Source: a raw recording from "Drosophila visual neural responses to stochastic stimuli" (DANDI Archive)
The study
The authors alter ion channel expression in single cell types of the fruit fly motion-detection circuit, and use two-photon imaging of the optic lobe during visual stimulation to ask how the timing of excitatory and inhibitory inputs relates to the speed tuning of motion detection. Tm3 is one of the excitatory inputs to the direction-selective T4 cells.

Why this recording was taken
It is one of many, covering control and manipulated flies. This living female carries RNAi against the calcium channel cacophony in Tm3. The single panel shows GCaMP6f fluorescence in Tm3 axons (brighter when calcium rises; excitation 930 nm). The clip lasts about 60 s, cut from late in a longer session: 195 frames, each averaging 4 raw frames, about 0.31 s apart if the stated 13 Hz rate is right (the series header says 3 Hz, taken to be an error). Averaging and 1 px smoothing hide fast changes. Contrast is fixed within this movie but is not comparable between movies. Frames appear already motion-corrected, so jumps or black margins may be artefacts; stripes or uniform flicker are probably stray stimulus light. The stimulus and its times are not stored, and the scale is not recorded. The clip was not chosen for its content and may be uneventful.
Question for this recording: does fluorescence in the Tm3 axons change during the clip and, if so, where and when?

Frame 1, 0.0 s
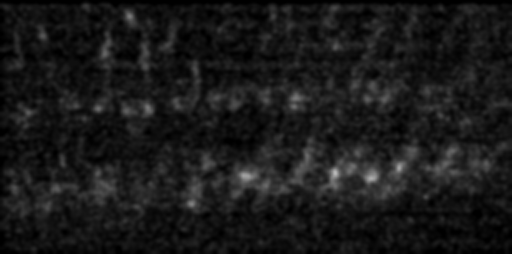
Tm3 neurons repeat across the columns of the medulla, and their processes appear here as thin parallel neurites linking two bands of swellings. From known Tm3 anatomy, the more strongly labelled band is probably the terminals in layers M9-M10, where Tm3 contacts T4 dendrites. The fainter band is probably the M5 arbor, where L1 provides input, although the frame does not mark the layers.

In other work, Tm3 depolarizes when light increases: L1 hyperpolarizes and releases less glutamate, relieving inhibition of Tm3. Calcium then enters its terminals through voltage-gated channels and drives cholinergic excitation of T4, which compares it with differently timed inputs from neighbouring columns. Cacophony is the pore-forming subunit of the fly's main presynaptic Cav2 channel. Knocking it down in Tm3 should reduce or reshape calcium entry, testing how this input's timing contributes to T4 speed tuning. Remaining cacophony or other channels could still carry calcium.

At this moment GCaMP6f fluorescence is low and uneven, with a few bright boutons in the deep band and dim neurites between the layers. These boutons may hold more calcium, but more indicator or more membrane in the focal plane would look the same. One frame cannot separate rest from response, so this is only the reference state.

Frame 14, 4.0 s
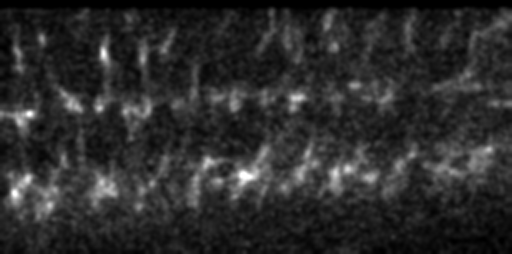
Tm3 axons are now showing local calcium responses, at different times in different columns. By 1.8 s, three neighbouring boutons in the deep band had nearly doubled within one frame, along with M5 arbors in roughly the same columns, while the outermost columns at the opposite end of the row stayed dim. Those outermost columns started to rise at 2.2 s, when the first group was already past its peak; their terminals doubled from 1.8 to 2.5 s and their M5 arbors brightened too. Nearly everything, including the tissue between the layers, darkened at 2.8-3.1 s, so that dip is probably partly optical. From 3.4 s the outermost columns were bright again, and by 4.0 s the middle columns and the neurites above M5 had brightened as well.

Because Tm3 is retinotopic, the local pulses probably reflect brightening in different parts of the visual field, although the stimulus is unknown. Joint signals in both layers suggest depolarization spreading through the same cells. Calcium can therefore still rise in the terminals despite cacophony knockdown, through residual cacophony or other channels; without a control, any reduction cannot be judged. The margin also shifted between 2.2 and 2.5 s, so some focal movement may add to the wider rise.

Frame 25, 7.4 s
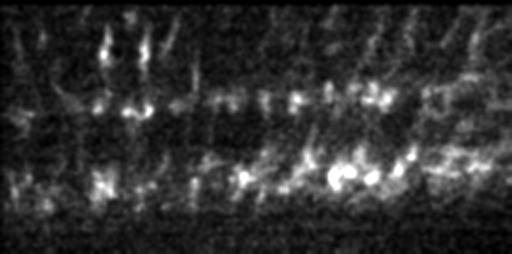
Most Tm3 columns now hold raised calcium together, and within this shared state different columns peak at different times. Middle-column terminals and their M5 arbors peak at 4.3-4.6 s, nearly three times their starting level, and stay well raised through 7.4 s. One neighbouring group instead pulses: its deep-band terminals brighten by 4.6 s, dip at 5.2 s, recover at 5.5 s, then fade over about 1.3 s to a low at 6.8 s. By 7.4 s they exceed all their earlier levels here, and the M5 arbors of the same columns rise with them. Calcium entry despite the knockdown is therefore repeatable, and the joint rise again fits depolarization of whole cells.

The outermost columns at the opposite end of the row follow another course: their terminals are bright at 4.0 s, weak at 5.5 s, partly recovered at 6.8 s and weak again at 7.4 s, and at 7.4 s their M5 arbors fall too while the pulsing group climbs. Stray light or uniform flicker would not produce this opposition. It probably reflects different columns seeing brightening at different times, although a tilted focal shift could contribute, since some neurites also sharpen or fade.

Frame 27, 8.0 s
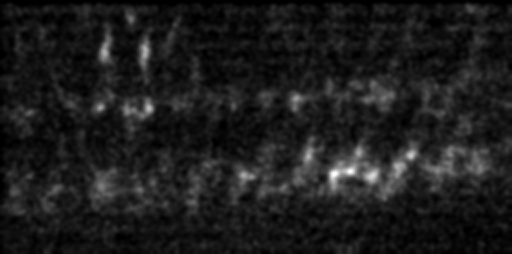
Calcium is falling in Tm3 cells across nearly the whole row, ending the strong response seen at 7.4 s. The most active deep-band terminals shrink to small bright cores by 7.7 s and dim further by 8.0 s, while their M5 arbors fade nearly to the surrounding level. Terminals in other columns fade over the same 0.6 s, so this decline is shared, unlike the earlier opposed changes.

Probably depolarization has ended, calcium entry has dropped, and pumps and buffers are clearing calcium, with GCaMP6f unbinding adding to the lag. A widespread loss of light-driven excitation would explain the synchrony, but the stimulus is unknown. The active terminals remain brightest, perhaps because they started higher; they were near saturation, so their decay rate cannot be compared fairly with M5.

The fall is uneven: two neurites above M5 and their arbors keep much of their signal, probably reflecting more indicator there. Loss of stray light alone would not do this, but a focal shift could contribute, since many fine neurites also fade.

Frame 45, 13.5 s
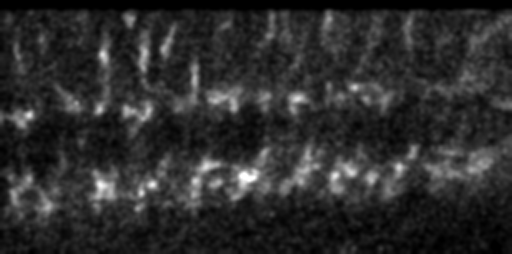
Tm3 calcium settles to a low along the row and then rises again in most of it. The group that peaked at 7.4 s loses about 40% of its signal from 8.0 to 10.2 s and then hovers, apart from a brief partial rise at 10.8 s shared weakly with its M5 arbors. Elsewhere terminals lie close to their starting level, so excitation has probably ended there and calcium has been cleared.

From 11.7 to 12.3 s the outermost and middle columns nearly double in both layers, while the formerly active group changes little. After a one-frame dip at 12.9 s the rise continues, and by 13.5 s the middle terminals are about 2.7 times their 11.7 s level, with their M5 arbors and a neurite above them. Joint gain in arbors, neurites and terminals suggests calcium entry following depolarization of whole cells, perhaps driven by brightening in their part of the visual field.

The tissue margin shifts during the first step and neurites sharpen, so movement may add to it. From 12.3 to 13.5 s the margin holds still while signal keeps climbing, which movement along that axis does not explain, though focal drift remains possible. A comparable rise began near 2.2 s, about 10 s earlier; one repeat is too few to establish a rhythm.

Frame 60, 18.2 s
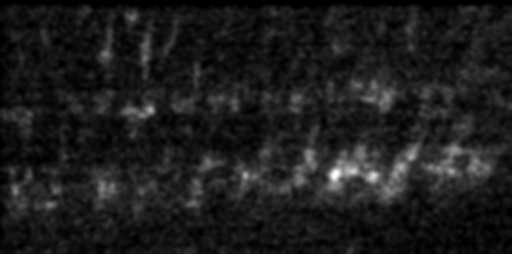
Most Tm3 columns keep raised calcium for about another 4 s, and one group of neighbouring columns takes it up twice, more strongly the second time. Its deep-band terminals brighten by 13.8-14.2 s, fade to a low near 15.4-16.0 s, begin recovering at 16.3 s, clip at 17.2 s and peak at 17.5 s. Their M5 arbors rise and fall with them, again suggesting depolarization shared along whole cells. These are probably the columns that responded at 7.4 s. Middle columns stay well raised throughout and peak again with them, while terminals at the opposite end decline after 16.3 s and are low at 17.2 s. The response at 17.2-17.5 s also includes the adjacent end of the row.

Movement could mimic part of this, but the same fine neurites are visible at 14.2 and 17.2 s. The active terminals are nevertheless brighter at 17.2 s, while M5 arbors at the opposite end are dimmer, which favours local calcium entry, perhaps driven by repeated brightening in that part of the visual field.

By 18.2 s nearly all columns have dimmed, with the margin unmoved. Excitation has probably ended along the row, leaving calcium to be cleared; the active terminals remain brightest. The shared rise that began near 12.3 s thus ends after about 5.5 s, much like the one from about 2.2 to 7.7 s.

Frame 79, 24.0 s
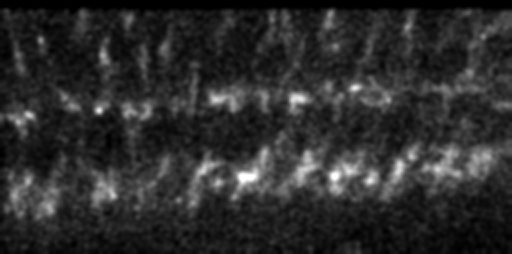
The Tm3 group that peaked at 17.5 s rises briefly again before the row falls to a low. Its deep-band terminals gain about a quarter and its M5 arbors about half from 18.2 to 18.8 s, while terminals at the opposite end stay at their low level. Uniform light would not do this, so a short second calcium pulse is likely. By 20.3 s both layers are dim everywhere. The same group brightens once more at 21.5 s and loses the gain by 21.8 s.

At 22.2 s nearly every column jumps for a single frame, and neurites above M5 appear with it, so movement may contribute. A lasting rise follows from 22.8 s: the outermost terminals more than double between 22.5 and 23.4 s, and a middle terminal peaks at 23.7 s at nearly four times its 20.3 s level, with nearby M5 arbors. The margin barely moves from 23.1 to 24.0 s while these signals climb. This favours calcium entry shared along the cells, strongest in the middle columns.

Row-wide rises began near 2.2 and 12.3 s as well, so this third one, about 10 s later, suggests a repeating stimulus that raises calcium in most columns together.

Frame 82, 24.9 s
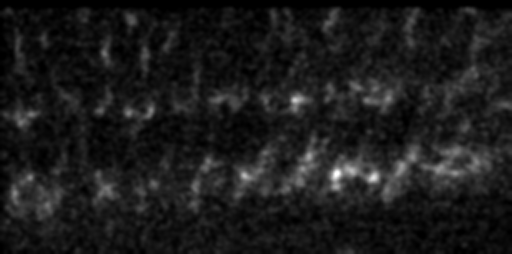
Calcium is falling in the middle Tm3 columns, ending their peak at 23.7-24.0 s, while the group that led at 17.5 s loses less. The middle terminal shrinks step by step to about half its 24.0 s brightness by 24.9 s, and M5 arbors there fade over the same 0.9 s. Calcium clearance and GCaMP6f unbinding after excitation ends would give this gradual loss. Terminals elsewhere dim too, as does the haze between the layers, so reduced stray light or a small focal shift may add to the row-wide part.

In the neighbouring group, two terminals dip at 24.3 s and recover a little by 24.6 s, but stay below their 24.0 s level. They become the brightest in the row mainly because the middle columns fade faster. A uniform loss of light cannot explain this change of rank, so excitation or calcium probably persists longer in these columns, which appear to be those active at 7.4 and 17.5 s. A new round of calcium entry is not supported, and their M5 arbors decline rather than rise.

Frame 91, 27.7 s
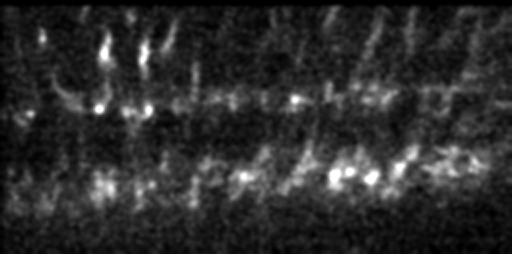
The Tm3 columns that responded at 7.4 and 17.5 s lose calcium, then take it up strongly again. Their deep-band terminals dim from 25.2 s to a low at 26.5-26.8 s, recover by 27.1 s, clip by 27.4 s and are brightest at 27.7 s, with M5 arbors of the same columns rising too. This again fits depolarization shared along whole cells.

This group now shows the same sequence in three cycles about 10 s apart: a moderate rise while the whole row is raised, a low, then its strongest rise near the end of that shared state. That strengthens the case for a repeating stimulus, although its timing is not stored.

The low is partly optical, because tissue between the layers and the group's M5 arbors fall below their resting level at 26.5 s. Even so, the outermost columns at the opposite end stay above rest in both layers, so they had not lost their calcium. In the final step those outermost columns brighten at 27.1 s and then fade while the recurring group keeps climbing, which uniform light would not produce. Neurites above M5 and arbors in columns toward that end brighten sharply at 27.7 s; calcium may rise there as well, but newly visible neurites suggest some focal change.

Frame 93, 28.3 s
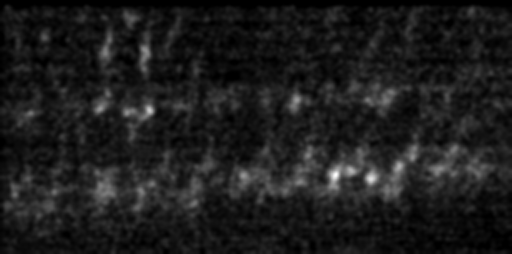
Calcium is falling across nearly the whole Tm3 row, ending the strong rise at 27.7 s. Over 0.6 s the clipped deep-band terminals shrink to smaller, dimmer cores, while other terminals, M5 arbors and the neurites above them fade through 28.0 s to 28.3 s. Depolarization has probably ended, leaving pumps and buffers to clear calcium. A fall over a few tenths of a second is plausible for GCaMP6f.

A similar row-wide fall followed this group's peaks at 7.4 and 17.5 s, so a third, again about 10 s later, makes a shared, stimulus-linked loss of excitation more likely than chance movement alone. Repetition does not exclude stimulus light leaking into the detector, but losing a uniform glow would not dim bright terminals and neurites much more than the tissue between layers, as happens here. Some focal shift remains possible: fine neurites nearly disappear and a middle M5 arbor changes shape. The active terminals remain brightest, as after earlier peaks.

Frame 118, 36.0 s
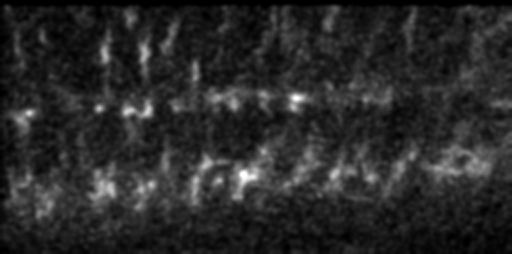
The Tm3 columns that peaked at 27.7 s signal in further brief pulses, and after a row-wide low most other columns take up calcium. The group's deep-band terminals are dim by 28.9 s, nearly double by 29.5 s, sink at 30.5 s, rise again at 30.8-31.1 s and reach a low at 32.0 s. Their M5 arbors follow, while terminals at the opposite end change much less. Calcium therefore fell after 27.7 s and re-entered, rather than staying high. The group also rebounded at 18.8 s, soon after its previous peak, but the rest of the row brightens slightly each time here, so a focal shift may add.

From 32.0 to 32.9 s middle-column terminals rise more than threefold and those at the opposite end more than double, with their M5 arbors, while the margin moves little. They stay raised through 36.0 s, when a middle M5 arbor clips. The recurring group's terminals recover only partly over this time. The tissue between the layers brightens by far less, so this reversed ranking favours local calcium entry, perhaps because brightening now reaches another part of the visual field.

Similar rises began near 2.2, 12.3 and 22.8 s, so a fourth, again about 10 s later, strengthens the case for a repeating stimulus that affects the two groups differently.

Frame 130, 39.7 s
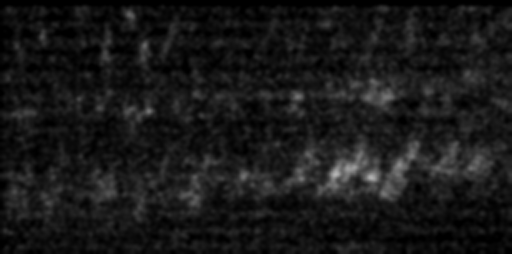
Calcium rises again in the Tm3 columns that peaked at 7.4, 17.5 and 27.7 s, just before most of the row loses it. Middle columns and those at the opposite end are still raised through 36.9-37.2 s, with a partial dip at 36.3-36.6 s. At 37.2 s three neighbouring deep-band terminals of the recurring group clip, and M5 arbors in roughly the same columns brighten more modestly. A fourth peak about 10 s after the last makes a repeating drive the likeliest explanation, although the stimulus timing is unknown.

From 37.2 to 38.5 s middle terminals lose more than half their signal and the opposite end returns near its low, while the recurring group stays high and is slightly brighter at 38.2 s than at 37.2 s. Uniform light cannot explain that contrast: excitation probably continues here after it has ended elsewhere. The group falls by 38.5 s, then rises briefly once more at 39.4 s, with its M5 arbors barely changing. Short rebounds like this also followed the 17.5 and 27.7 s peaks by one to two seconds.

By 39.7 s almost the whole row is dim, including the tissue between layers. Calcium is probably falling, but the active terminals also blur and change shape, so movement or stray light contributes to this last step.

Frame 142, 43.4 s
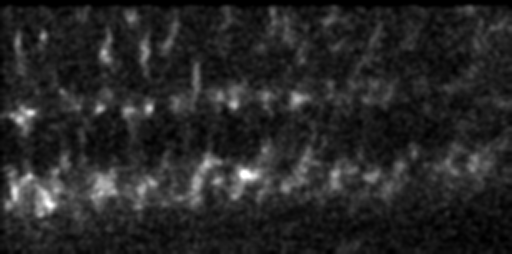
Tm3 calcium reaches a low along the whole row, then rises in the middle columns and, more abruptly, in those at the opposite end from the recurring group. The recurring group's terminals stay the brightest but fade, unevenly, to a low by 41.5 s, when both layers are dim everywhere. They partly recover at 41.8-42.2 s, then weaken as a middle terminal overtakes them from 42.2-42.5 s. After a brief row-wide dip at 43.1 s that middle terminal clips by 43.4 s.

In that last frame the outermost columns more than double in the deep band and in M5, while the recurring group's terminals stay dim. The gap between the layers brightens only slightly, so stray light is far too small to explain the rise. Calcium entry following depolarization of whole cells fits best, though sharper neurites above M5 suggest some focal change.

The middle columns also began rising near 2.2, 12.3, 22.8 and 32.6 s, and the row-wide lows near 10-12, 20-21 and 32.0 s are similarly spaced. This fifth rise supports a roughly 10 s drive reaching different columns with different timing, probably through their different receptive fields.

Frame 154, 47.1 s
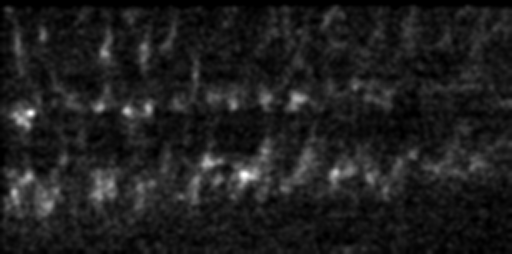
Most Tm3 columns hold raised calcium through this interval, interrupted by brief shared dips. The outermost columns that jumped at 43.4 s lose about a third of their terminal signal by 43.7 s, while the middle terminal holds, so that first loss is probably local. By 44.6 s the whole row has dimmed, including the tissue between the layers and the recurring group, so a focal change may contribute.

From 45.2 to 46.2 s the outermost terminals recover almost to their 43.4 s level, and their M5 arbors rise about a third above theirs. The two layers therefore rise and fall together, with the larger gain in M5. Whole-cell depolarization fits this best; arbors and terminals may handle calcium somewhat differently, but sharper neurites above M5 suggest that focal movement also favours the arbors. The middle terminal peaks at 46.2 s too. Calcium entry can thus be renewed several times within one period of activity despite the knockdown.

By 46.8-47.1 s most columns have faded partly but remain above rest. The recurring group's terminals are dim throughout, at about their resting level by 47.1 s, with no clear local rise. It is therefore silent while the columns around it are active, which uniform light would not produce.

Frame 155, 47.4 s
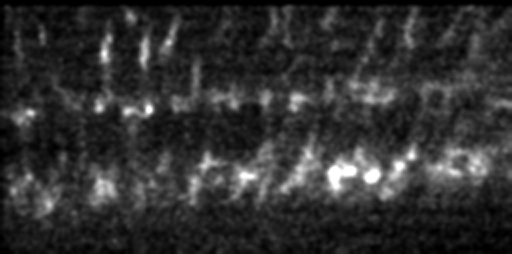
The recurring group of Tm3 columns takes up calcium strongly again, a fifth peak after those at 7.4, 17.5, 27.7 and 37.2-38.2 s. Within one 0.3 s step its neighbouring deep-band terminals nearly triple and clip, terminals toward the adjacent end of the row rise about as much, and M5 arbors in these columns more than double. So fast a rise, from about the resting level, fits depolarization opening voltage-gated channels, either residual cacophony or others, and the regular spacing makes a drive repeating about every 10 s very likely.

Meanwhile the outermost M5 arbor at the opposite end dims and its deep-band terminals barely change, which uniform stray light would not produce. Middle columns brighten too, by about a third, so the response fades gradually with distance from the recurring group. Neurites above M5 sharpen across much of the row, so some focal movement probably adds to the weaker gains, but it is unlikely to explain the large terminal rise.

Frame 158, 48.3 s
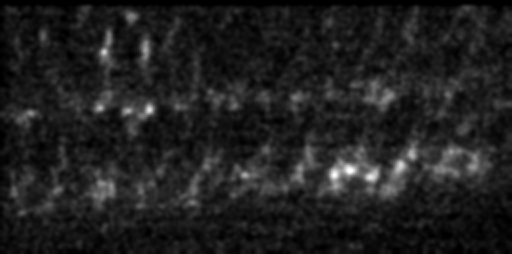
Calcium is now falling in the recurring group of Tm3 columns, ending the fifth peak, but the decline does not begin everywhere at once. By 47.7 s middle terminals and those at the opposite end have already faded, while the recurring group's terminals still clip and M5 arbors in their part of the row hold their signal. Calcium entry there probably outlasted that in other columns, although clipping could hide an early fall. By 48.0 s these terminals are shrinking, and by 48.3 s they are small cores, still the brightest in the row, with their M5 arbors much dimmer. Clearance after depolarization ends fits this stepwise loss.

Similar falls followed the earlier peaks, which supports a drive that switches off in each cycle. The tissue between layers also darkens and most fine neurites nearly vanish, so less stray light or a focal shift may contribute. Two neurites above M5 again keep much of their signal, as at 8.0 s, consistent with more indicator there.

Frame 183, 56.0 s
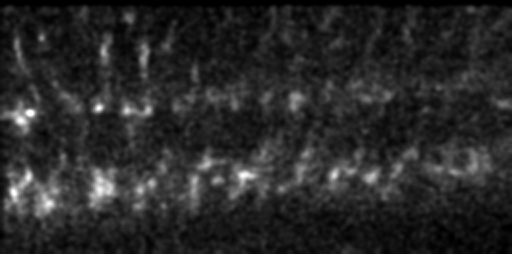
Tm3 calcium falls to a low along the row, then rises in the middle columns and finally most strongly at the end opposite the recurring group. The recurring group's terminals fall by 49.2 s, then fluctuate weakly through 52.6 s without another strong peak, and are no longer dominant by 53.5 s. Clearance with weak remaining excitation fits this, although dimmer tissue between the layers leaves room for focal shift or less stray light.

A middle deep-band terminal nearly doubles from 51.7 to 52.3 s, dips at 53.5 s and recovers by 54.8 s, when both layers are raised along most of the row and sharper neurites suggest some movement. The outermost columns climb more slowly from 53.8 s. After a shared dip at 55.1-55.4 s, their terminals and M5 arbors nearly double by 56.0 s, the outermost arbor clipping, while middle M5 arbors end dimmer than at 54.8 s. Uniform light cannot explain this contrast. Local calcium entry shared along whole cells fits best, though an outer neurite also sharpens, so a tilted focal shift may add.

This is the sixth such rise in the middle columns, again about 10 s after the last, and supports a repeating drive to which different columns respond with different timing.

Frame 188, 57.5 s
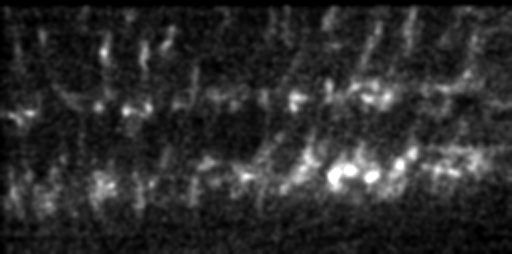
The recurring group of Tm3 columns takes up calcium strongly for a sixth time, about 10 s after its 47.4 s peak, while the outermost columns at the opposite end are losing theirs. At 56.9 s most terminals and M5 arbors dip, and the tissue between layers and the neurites above M5 darken too, so part of this dip is probably optical. It is not a full low: the outermost terminals remain about twice, and their M5 arbors about three times, their resting level. By 57.2 s two of the recurring group's deep-band terminals clip while middle terminals recover by about half, so part of this step may be shared and optical.

The next 0.3 s is more telling: a third terminal clips, neighbouring terminals and their M5 arbors brighten, and the outermost columns dim by about a quarter or more in both layers. Uniform light cannot do this. Depolarization spreading through whole cells, opening residual cacophony or other calcium channels, fits best. Neurites above these M5 arbors brighten too, which could be the same calcium signal or a tilted focal shift. The six regular peaks strongly support a repeating drive, with these columns responding most strongly as activity elsewhere ends.

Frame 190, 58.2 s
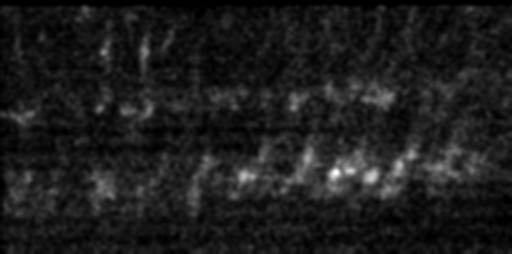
Calcium is falling in the recurring group of Tm3 columns, ending the sixth peak. At 57.8 s its three main deep-band terminals still clip, though over smaller areas, and the M5 arbors of the same columns have dimmed only partly. The larger step follows: by 58.2 s these terminals are small cores, still the brightest in the row, and their M5 arbors are faint. Depolarization has probably ended, so calcium entry drops while pumps and buffers clear what remains. Clipping could hide an earlier start in the terminals.

Neurites above these arbors fade over both steps and nearly vanish, whereas two nearer the opposite end keep much of their signal, as after earlier peaks. That fits calcium falling along whole cells, but a tilted focal shift remains possible, since arbors also blur and change shape. Terminals elsewhere and the tissue between layers darken too, so part of the last step may be optical. A fall within a second of each of several peaks still favours a repeating drive.

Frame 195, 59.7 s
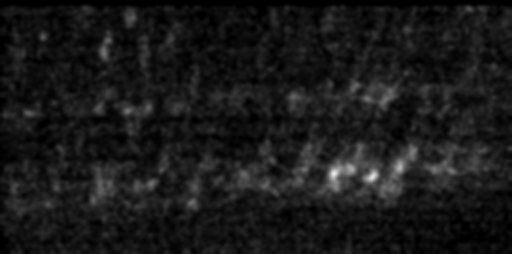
The recurring group of Tm3 columns keeps losing calcium after its sixth peak, then rises once more, briefly. Its deep-band terminals dim gradually until 59.1 s but remain the brightest in the row, while most other terminals and M5 arbors are faint. Slow clearance or weak residual excitation could sustain them, though more indicator there would also keep them bright.

At 59.4 s these terminals gain more than half and clip, and by 59.7 s they have fallen back near their 59.1 s level. The outermost terminals do not change and their M5 arbors dim, so uniform light is not the cause, but neurites above M5 brighten and fade with the pulse, so a small focal shift may add. Short rebounds in this group also followed its peaks at 17.5, 27.7 and 37.2-38.2 s by about one to two seconds. A small second calcium pulse is therefore plausible, though it lasts a single averaged frame here.

The clip therefore ends near a low. Its best-supported changes are six shared periods of raised calcium about 10 s apart, each capped by a peak in this group. Tm3 terminals still show calcium signals despite the cacophony RNAi, but without a control in this recording their size and timing cannot be attributed to the knockdown.

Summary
Tm3 neurons carry light-increment signals from M5, where L1 provides input, to terminals in M9-M10 that excite T4. In other work their calcium rises when light comes on [PMC6845231]. Presynaptic calcium channels, mainly cacophony, normally couple depolarization to release; here RNAi targets cacophony in Tm3. Calcium signals nevertheless rose and fell in a cycle of about 10 s. In each cycle most of the row was raised in both layers for about 5-6 s, from roughly 2.2, 12.3, 22.2, 32.6, 42.2 and 52.3 s, and then fell to a low. Middle and opposite-end columns led these periods, rising two- to threefold or more. One group of neighbouring columns was strongest as each ended, peaking at 7.4, 17.5, 27.7, 37.2-38.2, 47.4 and 57.5 s with its M5 arbors, and lost most of this rise within one to two seconds. Depolarization shared along whole cells, opening residual cacophony or other calcium channels, probably explains the joint rises. A repeating stimulus seen through different receptive fields probably explains the order, although its timing is not stored. Four other flies in the dataset, including two controls, showed activity at a similar interval (less regularly in one control), which supports a stimulus cycle rather than something peculiar to this fly.

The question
Yes: fluorescence changes along the whole row, in deep-band terminals and M5 arbors, in six cycles about 10 s apart. Where it is greatest changes within each cycle: at 36.0 and 43.4 s middle and outermost columns lead while the recurring group is weak, and at 47.4 s that group clips while the outermost columns do not rise. Uniform stray light cannot produce this, and the rise at 32.9 s and the falls near 8 and 18 s came with little or no margin shift. Some brief row-wide dips and jumps (for example 2.8, 22.2, 26.5 and 56.9 s) are probably partly focal. Clipping hides peak size, and absolute times depend on the assumed frame rate. The movie cannot show what the knockdown changed: control clips exist, but their contrast, columns and perhaps stimuli differ.

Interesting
1. The recurring group peaked as activity in the outermost columns was ending, and in the fourth to sixth cycles it was weak while other columns were active. It may see a different part of the stimulus, or respond to the change when a stimulus ends. The order is clear; its cause is not. Test by aligning unaveraged traces to stimulus times and mapping receptive fields.

2. After several peaks this group rose again one to two seconds later (18.8, 29.5, 39.4 and 59.4 s) with little change at the opposite end. It could be a second stimulus feature, rebound excitation or a small focal shift. Confidence is low to moderate. Test with a calcium-insensitive reference label and faster frames.

3. Raised periods lasted about 5-6 s here, and about 5 s in another cacophony-RNAi fly, whereas one control showed mainly pulses of about 1 s and another gave irregular short pulses. The knockdown might prolong Tm3 responses, but different columns or stimuli could produce the same contrast. Confidence is very low with so few flies. Test with matched stimuli and many flies of each genotype.

